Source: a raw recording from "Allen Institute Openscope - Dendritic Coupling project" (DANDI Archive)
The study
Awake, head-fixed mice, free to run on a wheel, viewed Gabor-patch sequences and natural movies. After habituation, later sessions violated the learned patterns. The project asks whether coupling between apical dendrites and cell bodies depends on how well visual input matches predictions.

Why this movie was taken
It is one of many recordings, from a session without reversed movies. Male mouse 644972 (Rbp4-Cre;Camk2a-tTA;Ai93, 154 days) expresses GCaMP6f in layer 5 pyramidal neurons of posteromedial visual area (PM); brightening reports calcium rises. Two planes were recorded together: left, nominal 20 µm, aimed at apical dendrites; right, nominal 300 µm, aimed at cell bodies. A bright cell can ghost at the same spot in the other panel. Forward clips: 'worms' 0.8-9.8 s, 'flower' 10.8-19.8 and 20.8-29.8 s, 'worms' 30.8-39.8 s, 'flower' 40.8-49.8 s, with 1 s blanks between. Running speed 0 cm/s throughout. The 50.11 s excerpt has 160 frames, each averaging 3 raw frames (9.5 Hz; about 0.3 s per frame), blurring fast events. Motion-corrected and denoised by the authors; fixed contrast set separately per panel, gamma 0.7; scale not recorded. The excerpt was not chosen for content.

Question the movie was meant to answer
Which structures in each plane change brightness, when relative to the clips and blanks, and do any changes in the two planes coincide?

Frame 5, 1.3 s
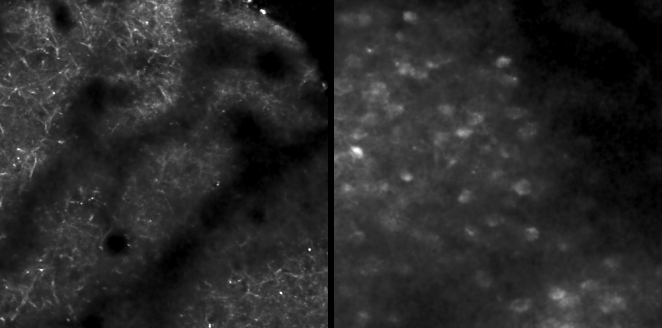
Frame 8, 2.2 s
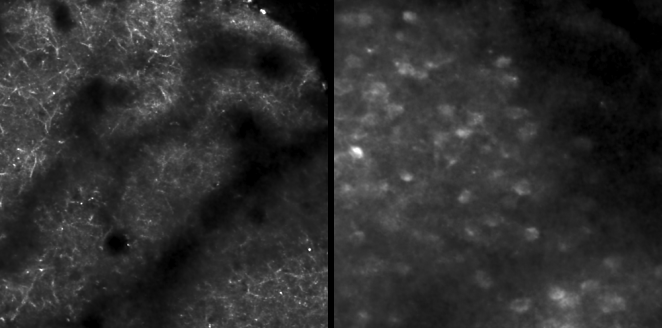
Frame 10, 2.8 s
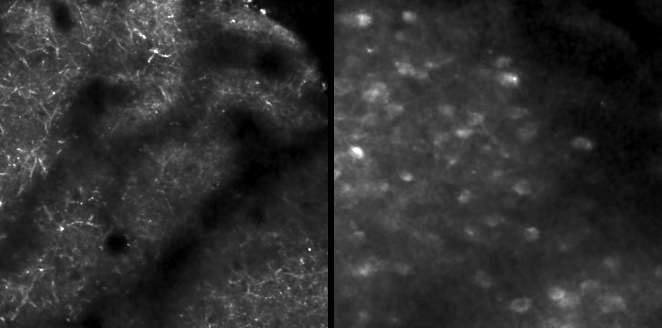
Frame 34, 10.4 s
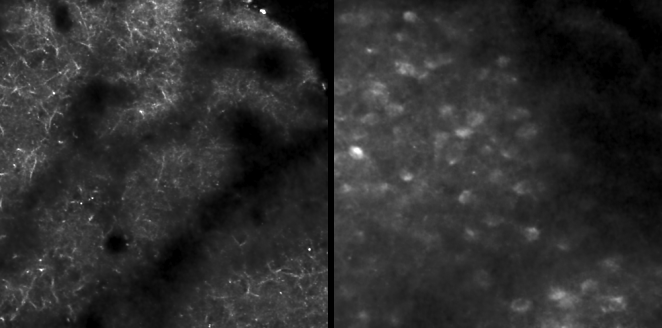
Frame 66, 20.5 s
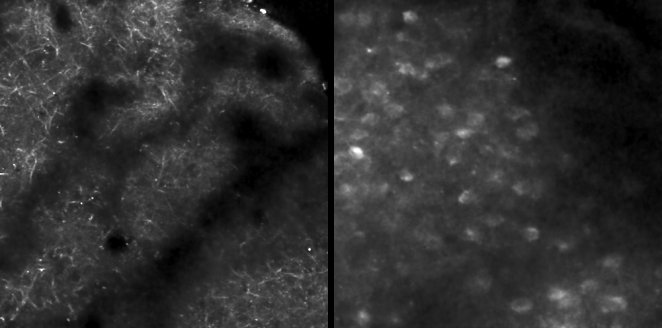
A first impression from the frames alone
The same two branch segments join two different tuft constellations, 5.7 s apart. Seen: at 8.5 s the straight branch and the short segment below it flare with forked branches beyond the second vessel and with a saturated deep soma. At 14.2 s the same two segments flare with a different set on the near side of the vessel, while that soma and the far forks stay quiet. The simplest inference is two neurons, both active at 8.5 s and one of them at 14.2 s. The alternative is one dendritic tree recruiting different branch subsets (branch-specific spikes), which would bear directly on dendritic coupling.

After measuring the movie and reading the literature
Same dendrite pieces flash with different partners
Two short pieces of dendrite near the brain surface flashed twice, each time with a different set of partners; several neurons firing together by chance in a crowded field is the likeliest reason, but two flashes cannot prove it.

What cannot be tested comes first: no z-stack, sparse label or session-long trace is available, so the owner of the island pieces is unknown, and everything rests on two large events in 50 s of a much longer recording.

The observation is right. A straight superficial branch and a short piece below it brighten at 8.5 s with forked branches across the second vessel and a deep cell body. The same pixels brighten at 13.9-14.2 s with another set, while forks and cell body stay at baseline. The image is steady to 0.2 px, and essentially only those two pieces are shared. The second set is wider than first described: one piece lies across the second vessel, and diffuse deep cells join.

The reading needs changing. In V1, layer 5 sibling branches correlate at 0.92 and branch-specific transients are under 3% (PMC6974354). If that holds here, two neurons do not suffice: the near-side set is silent at 8.5 s and the forks at 14.2 s. At least three units are needed, unless two cells' fibres overlap at both pieces.

The evidence for a separate island neuron is moderate. The island leads the forks by about 0.35 frame, a gap found in 2 of 16 reference events. Its lead over the near-side set, about 0.24 frame, has precedent in 3 of 16. At frame 90 the forks fire weakly and the island hardly does, but small events often miss partners, 8 of 32 in the reference, so this does not decide.

Several measurements go against it. Neither large island event is solitary; two random moments would both have three strong partners with probability about 0.07, or at least one with about 0.31. No deep cell follows the island in both events. The profile along the straight branch changes, which suits overlapping fibres or a local gradient. The branch was not found on other days. Wholly new partners on repeat are uncommon but occur elsewhere, 7 of 125 repeat pairs.

Could processing produce it? Axial blur in dense label could merge two fibres. Averaging three frames and the authors' denoising limit and may distort the timing, though they should treat all segments alike (inference). The short excerpt hides other island events. None of these would create two unrelated constellations from nothing.

I give about 55% to a separate island neuron, 20% to branch-subset events and 20% to overlapping fibres. PMC6974354 names dense labelling and overlap as sources of false local signals. No paper on this dataset was found. What is new is only this instance.

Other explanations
1. Branch-subset events in one tree (I+F, I+N or all), about 20%. For: same I pixels, near-saturating amplitude, no solitary island event, chance coincidence only 0.07-0.31. Against: I-F timing; branch-specific transients <3% and mostly smallest in V1.

2. Overlapping fibres, one from F's cell and one from N's, about 20%. For: dense label, axial blur, changed I1 profile. Against: needed at both I1 and I2 with <=0.5 px shift; I2 keeps its amplitude (589, 516). It would not explain the I-F lead.

3. The reader's two neurons with tuft-wide signals, about 3%: contradicted by silent N at 8.5 s.

4. Artefact, about 2%. Motion is <=0.2 px and there is no deep source. A single y scan direction cannot make upper pieces lead in event 1 and lower ones in event 2.

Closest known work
Nearest opened: PMC6974354, V1 layer 5 tufts, GCaMP6, awake. Same: sibling branches fire together (mean r 0.92), and the Fig. 1B caption contrasts four branches of one neuron with a branch of another in one plane; branch-specific transients <3%; dense label and overlapping dendrites named as sources of false local signals. Differs: sparse label with reconstruction, V1 not PM, no segment described as joining two constellations. Left as new: only this individual instance.

PMC10860604 (opened in part): earlier OpenScope V1 dataset, segments analysed individually.

PMC10192216, PMC11677229, PMC7001879: abstracts only, not opened. Cichon and Gan 2015 seen only as cited in PMC6974354.

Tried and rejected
Rejected: motion; ghost at the island; clipping as cause of the timing difference (persists on unclipped pixels).

Downgraded after a check: the frame-90 dissociation, since small events often drop out in partners (8 of 32); chance coincidence as 'cheap', since two of two with >=3 strong partners has probability about 0.07.

Not decisive: cell (140,285) matches I at frames 45-46 and about 59 but not 28; cell (105,20) matches event 1 only. At frames 58-60 I2 rises (z 5.9, I1 2.0) with N1-N3 and X <=1.8 and F1-F3 1.4-2.8, while S and (140,285) also rise: weakly against an N owner, neutral on F.

Failed: finding the branch on other days; first script, import error.

